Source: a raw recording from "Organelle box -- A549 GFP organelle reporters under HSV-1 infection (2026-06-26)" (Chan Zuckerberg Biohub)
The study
Live A549 human lung adenocarcinoma cells, each well carrying one GFP-tagged organelle marker, are left uninfected or infected with mCherry-tagged herpes simplex virus 1 at MOI 3 and imaged every 3 hours on a spinning-disk confocal.

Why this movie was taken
It is one uninfected control field (well A2) from a systematic collection comparing organelles with and without infection; it was not chosen for what it shows. With this marker there are 9 control and 32 infected fields. Four panels show the same field. Top left: GFP-tagged H2BC21, a chromatin marker, as a maximum projection that may not span the cells' whole depth. Top right: label-free phase reconstructed from brightfield, one plane. Bottom left: the virus's mCherry channel, one plane; no virus was added here. Bottom right: Hoechst (DNA), one plane. Seven frames, at 0, 3, 6, 9, 12, 15 and 18 h after virus was added to the infected wells; 0.352 µm per pixel. Fluorescence is reduced in size, shown at gamma 0.7 with fixed contrast, and may saturate. Bleaching, drift and focus are uncorrected. Cells can move, divide or detach unseen between frames, and fields of one well may overlap.

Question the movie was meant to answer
Over 18 h without virus, what do the chromatin marker, DNA stain, cell shape and cell number do, as a baseline for the infected wells?

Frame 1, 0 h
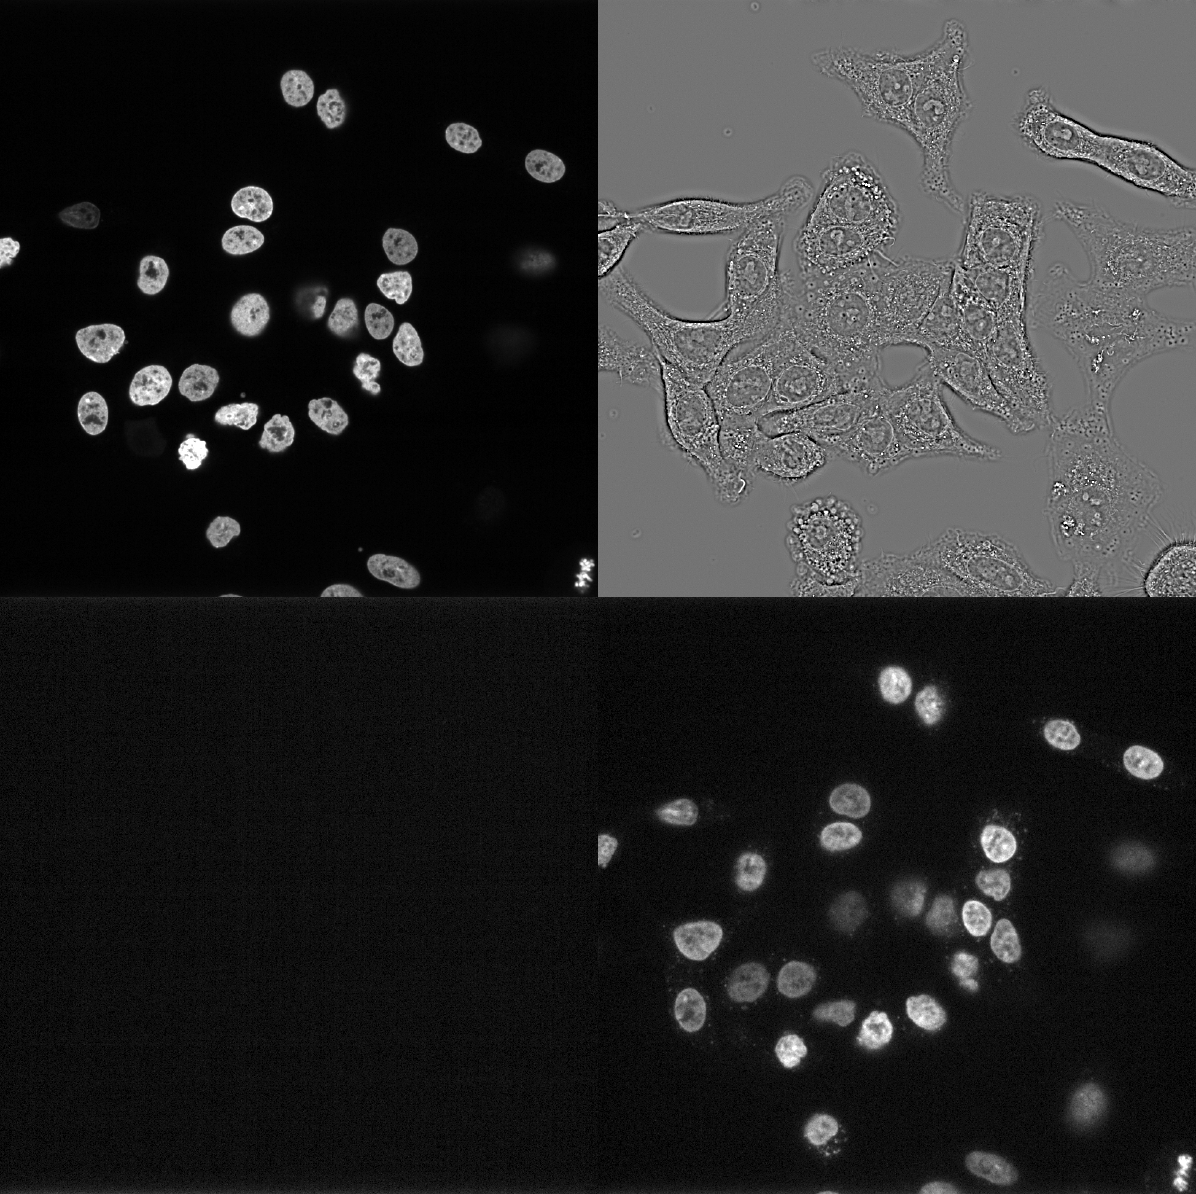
These A549 cells are a lung adenocarcinoma epithelial line carrying GFP-tagged H2BC21, a core histone H2B built into nucleosomes, so the signal follows how chromatin is packed and, at division, the chromosomes themselves. Hoechst binds the DNA directly and gives an independent check. In other work, HSV-1 replicates in the nucleus, where growing replication compartments push host chromatin to the rim (PMC6832731), and infected cells stop dividing and round up. This well asks what the same cells do without virus, and its mCherry channel is empty.

The culture is subconfluent and cycling. Most cells are spread and flat, joined in a central island with elongated cells at its margins. Their interphase nuclei are oval, with a fine chromatin mesh and dark gaps that match the nucleoli seen in phase. At the lower corner a rounded cell, anchored by thin retraction fibres and cut by the field edge, holds condensed chromosomes in a ragged bar in both markers, probably a metaphase or late prometaphase plate seen edge-on. A small, lumpy, very bright nucleus in a flat cell at the island's lower edge could be early prophase or a shrunken, stressed nucleus.

The baseline is not uniform: some nuclei are lobed or budded, one cell below the island is full of vesicles, and H2B level varies. One nucleus has clear Hoechst but weak H2B, probably reflecting low expression. One small cell near the lumpy nucleus shows no labelled nucleus in either marker, only a faint glow through its body. The blurred nuclei away from the island are likely out of focus.

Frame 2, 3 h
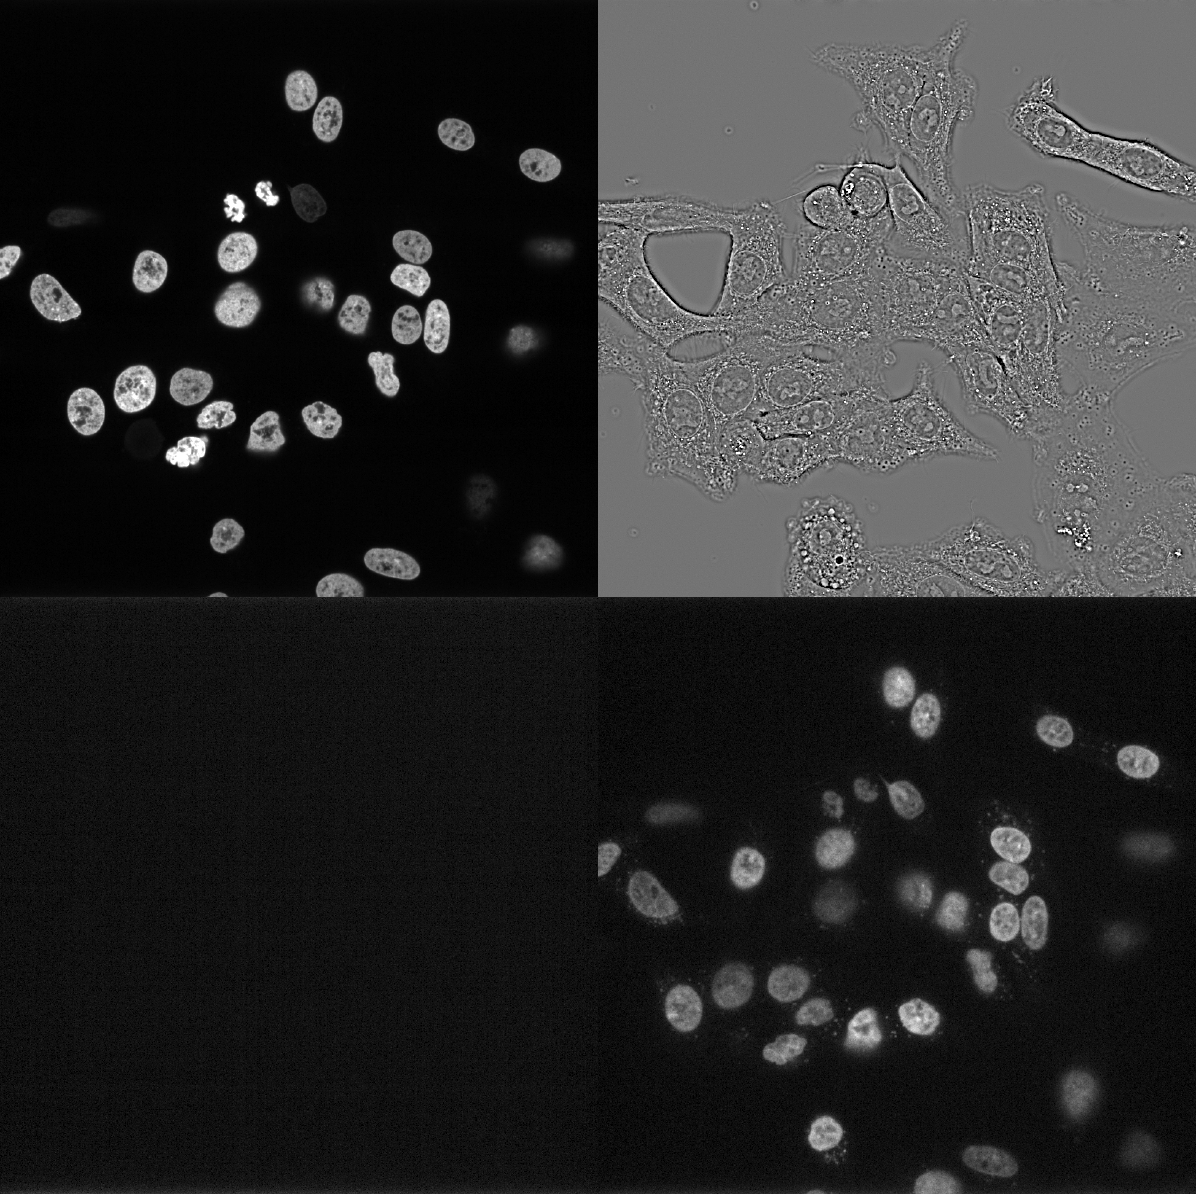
The control culture keeps dividing. The upper nucleus of the pair at the island's top edge has been replaced by two small, condensed chromosome masses of similar size, each in its own rounded cell and together holding roughly as much H2B as the mother nucleus did. This is probably late anaphase or telophase with cytokinesis under way; matched masses in paired round cells fit division better than apoptotic fragmentation. Their Hoechst is only about half as bright as the interphase nucleus beside them, despite the condensation. These chromosomes either carry little dye or lie off the single Hoechst plane. The lower nucleus of that pair stays in interphase.

The metaphase-like cell at the corner is gone, and a spread cell with an oval, decondensed nucleus lies near its place, so it may have exited mitosis and reattached, though its daughters cannot be traced.

The bright, lumpy nucleus at the island's lower edge has grown from about 88 to 111 µm² and become more lobed, but is still single in a flat cell. Prophase rarely lasts 3 h, so a misshapen interphase nucleus now seems likelier.

Cells also crawl: a weak-H2B cell with a tapered nucleus now abuts the dividing pair. It resembles the elongated cell at the left margin at 0 h, but another weak-H2B nucleus now lies in that place, so the link is uncertain. Other interphase nuclei keep their chromatin mesh and nucleolar gaps, and mCherry remains empty.

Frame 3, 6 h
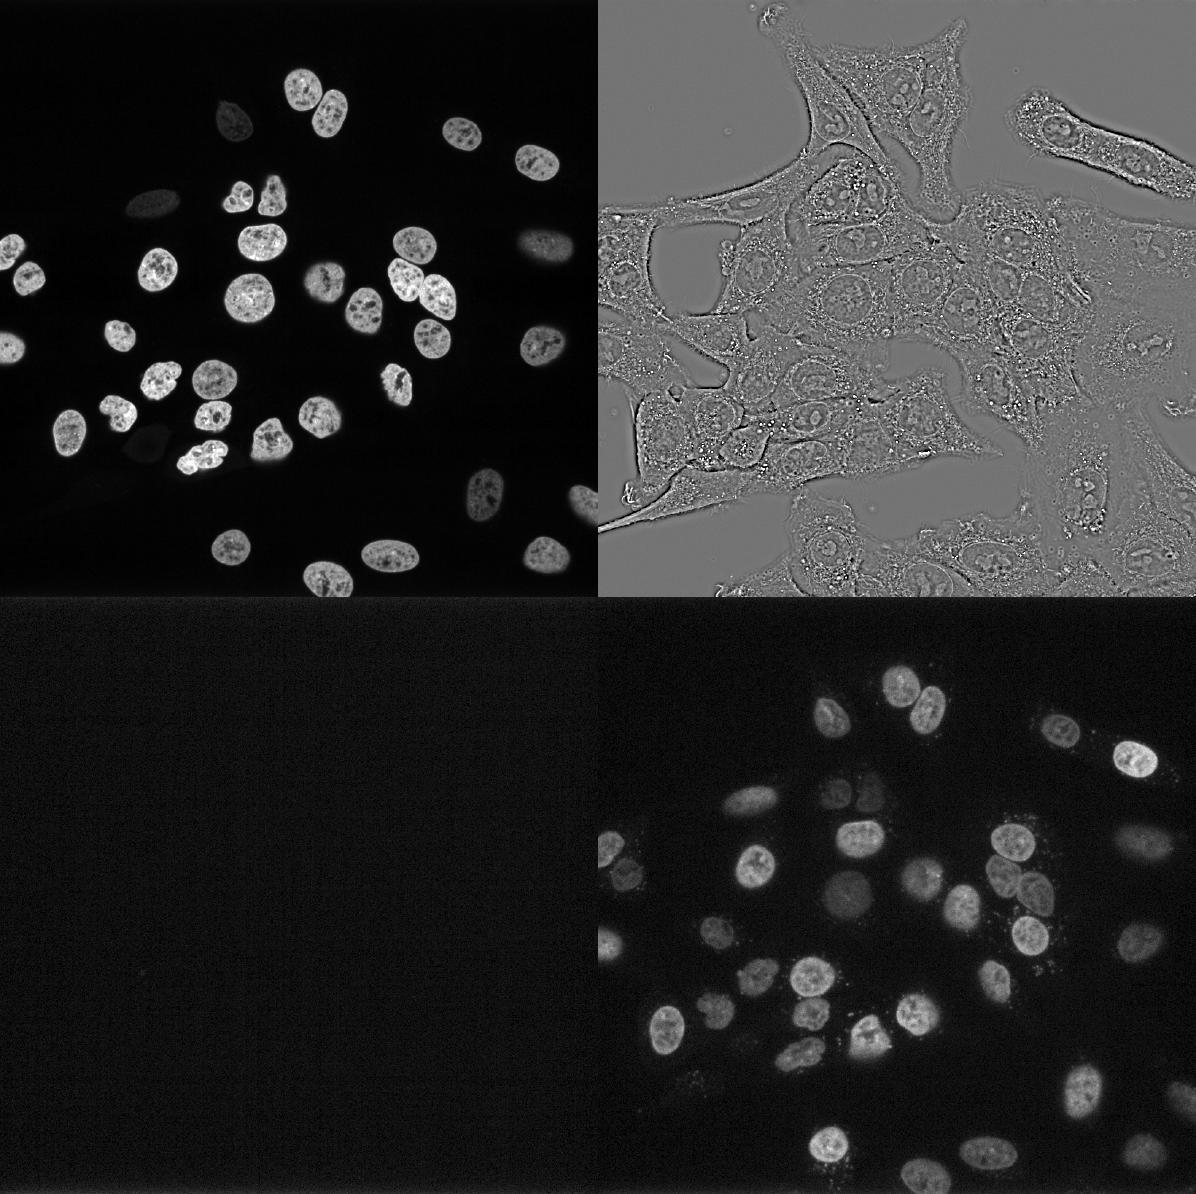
The control cells are completing divisions and returning to G1. The two condensed chromosome masses at the island's top edge have become two small nuclei with an open H2B mesh and dark gaps, one lobed, in cells that have flattened again. Their chromatin has decondensed and their nuclear envelopes have presumably re-formed, which confirms the division.

Two more divisions probably fell between frames. At the island's left side, one large nucleus gave way to two small, rounded ones, and another to two lobed ones nearby. All four have fairly dim Hoechst, like the known daughters, but crawling makes the pairing tentative.

The bright, lumpy nucleus at the island's lower edge has dimmed and lengthened, to about 137 µm², but is still single. Its loosening since 0 h argues against prophase or progressive death, and may reflect recent exit from an abnormal mitosis.

Cells keep moving in from outside. A long, thin cell has crawled along the island's lower left edge into space that was empty at 3 h; it has no clearly labelled nucleus in either marker. A weak-H2B cell, probably the dividing pair's neighbour, now extends outward, and the vesicle-filled cell has spread, with fewer vesicles, so it was not dying. Nuclei on the field's far side from this edge have sharpened, supporting a focus effect; mCherry stays essentially empty.

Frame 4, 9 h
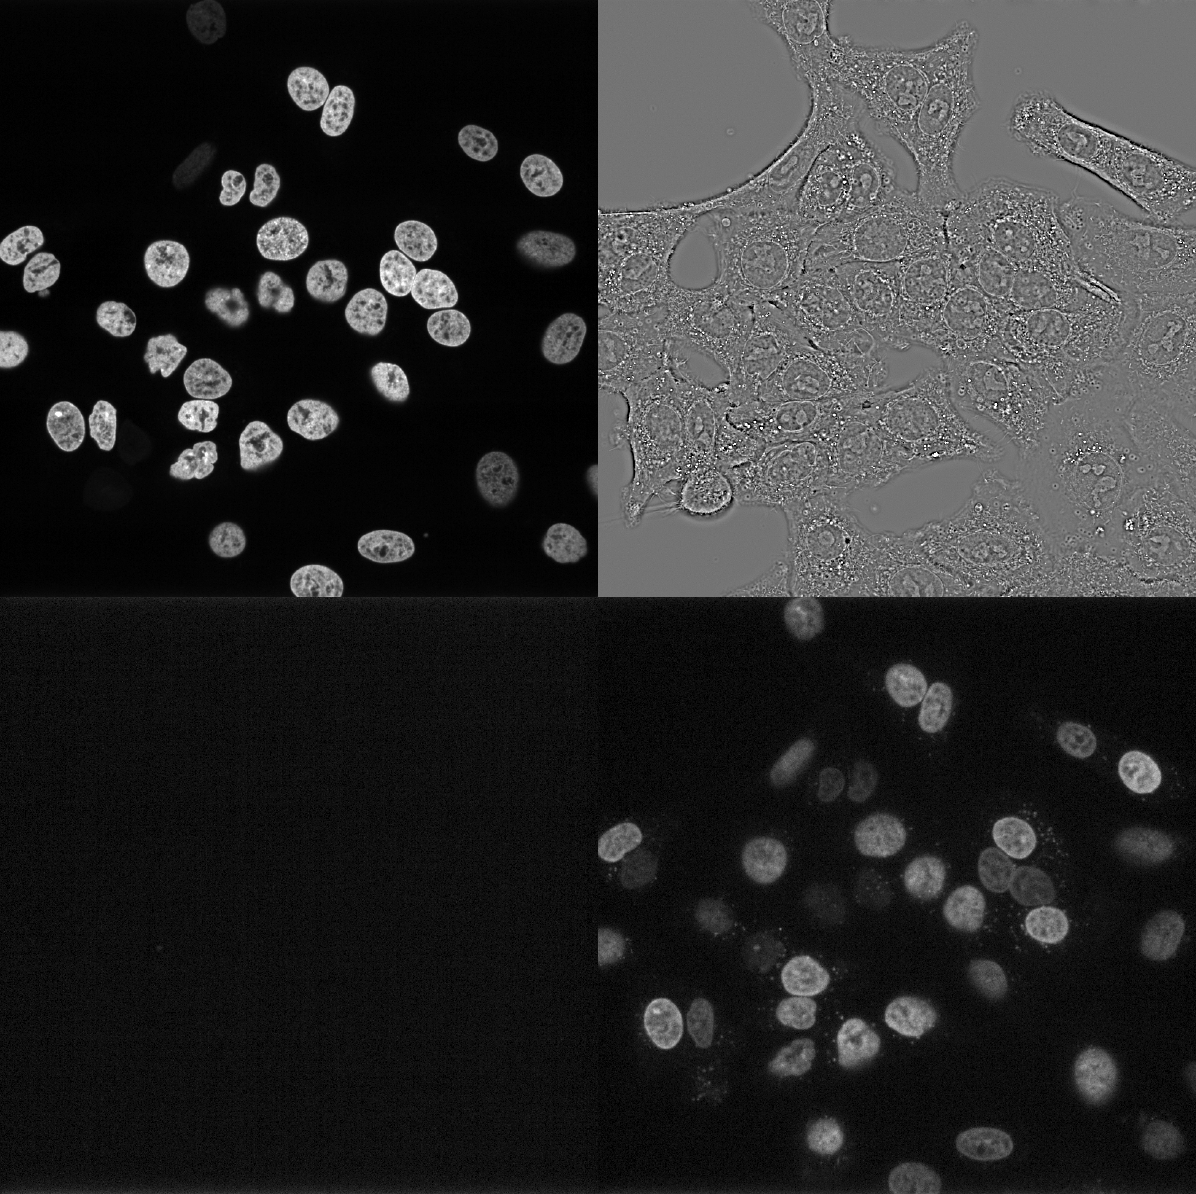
The control culture is still proliferating. In the island's centre, a large, round nucleus with finely granular chromatin, fitting G2, has given way to two smaller, lobed nuclei side by side. Mitosis, cytokinesis and chromatin decondensation probably all fell within these 3 h. Hoechst was already dim in the presumed mother. In the right cluster, two strong-H2B nuclei have also faded to about a third of their 3 h Hoechst without dividing, while two neighbours keep roughly two-thirds or more. Cells therefore lose dye at different rates, and dim Hoechst alone is weak support for a division.

Just above the new pair, an interphase nucleus has enlarged and its H2B has become coarsely granular, perhaps late G2 or early prophase. At the island's lower left edge a cell has rounded on retraction fibres, probably the elongated one that crawled in there by 6 h. A very faint glow fills its whole body, and neither marker shows a nucleus or condensed chromosomes, so nothing marks it as mitotic; stress or detachment is possible.

The first daughters persist as small, indented interphase nuclei, and the lumpy nucleus remains single and deeply cleft. Migration continues: a weak-H2B cell has apparently moved outward along its extension, while spreading neighbours narrow the island's left gap. The mCherry channel remains essentially empty.

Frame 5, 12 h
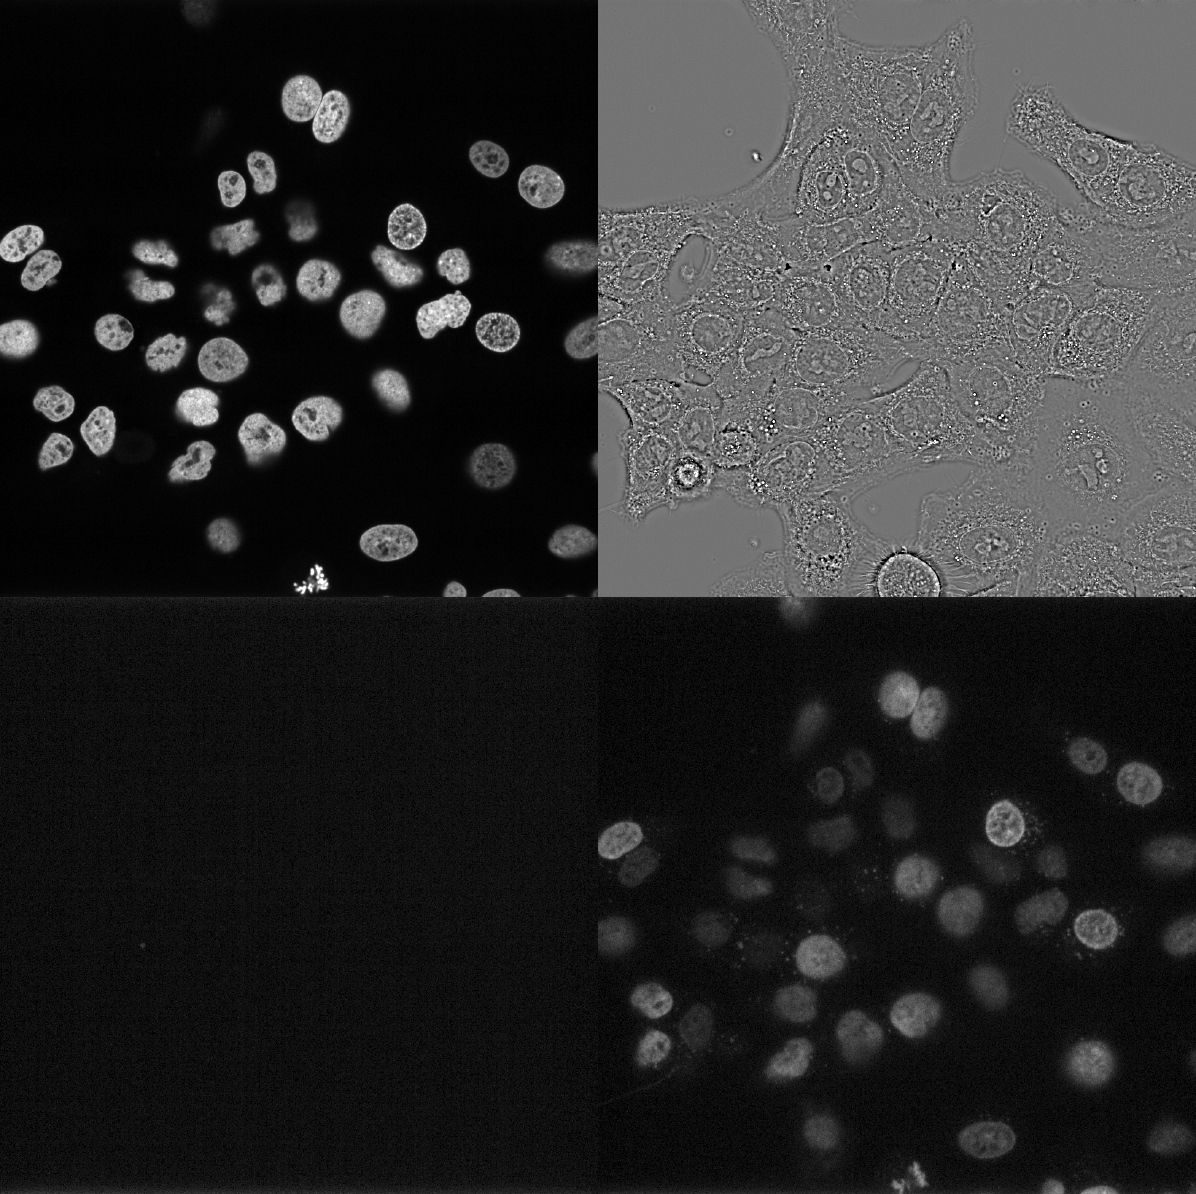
The control culture is still cycling, and several cells finished mitosis in these 3 h. The coarsely granular nucleus in the upper island has given way to two smaller, lobed nuclei, supporting the late-G2 or early-prophase reading at 9 h. The round nucleus to its left and the large oval one at the island's lower left edge have also each been replaced by a pair. An extra small nucleus in the right cluster may mark another division, but parentage is unclear.

At the lower edge, the cell with a large interphase nucleus has rounded up on retraction fibres. Its chromosomes are condensed into separate, unaligned bodies in H2B and Hoechst, fitting prometaphase. Two right-cluster nuclei have become coarsely granular, perhaps nearing mitosis.

The rounded cell without a labelled nucleus now looks smaller and more refractile, still without visible chromosomes in either marker, so stress or death seems likelier than mitosis. The vesicle-rich cell below the island shows more small droplets around an intact nucleus. Neighbours have almost closed the island's lower left gap. The mCherry channel remains essentially empty.

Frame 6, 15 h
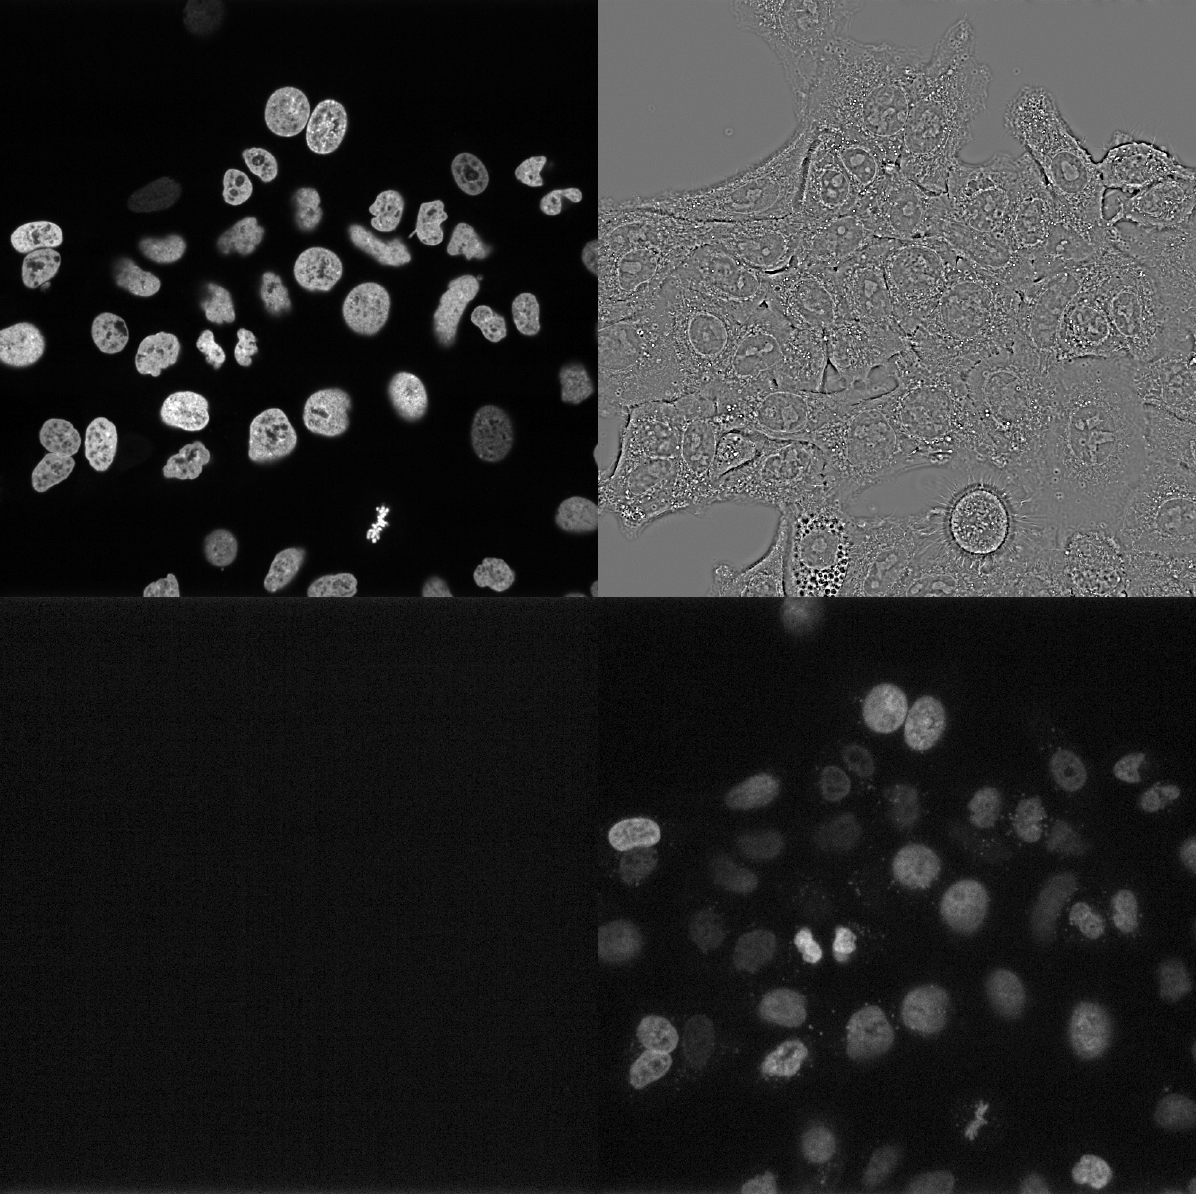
The uninfected cells are in a busy round of division. Both coarsely granular right-cluster nuclei have given way to pairs of smaller, lobed nuclei, which supports the late-G2 or prophase reading. The larger nucleus of the upper-right pair has also become two, in adjoining cells. One new daughter nucleus carries a thin H2B tail, possibly the remnant of a chromatin bridge. In the island's centre-left, a large round nucleus has been replaced by two compact masses, bright in both markers, fitting telophase; a cleft separates their cells, which are flat rather than rounded.

The rounded cell near the lower edge is probably a new mitosis: it occupies the place of the neighbouring oval interphase nucleus, and its chromosomes form a ragged bar, in late prometaphase or early metaphase. The earlier prometaphase cell has probably divided into the two small nuclei now near its site.

The refractile cell without a labelled nucleus is gone from its place, so it detached, respread or moved. The vesicle-rich cell first seen at 0 h has filled with large droplets or vacuoles around an intact, undivided nucleus, showing that such changes occur without virus. mCherry stays empty.

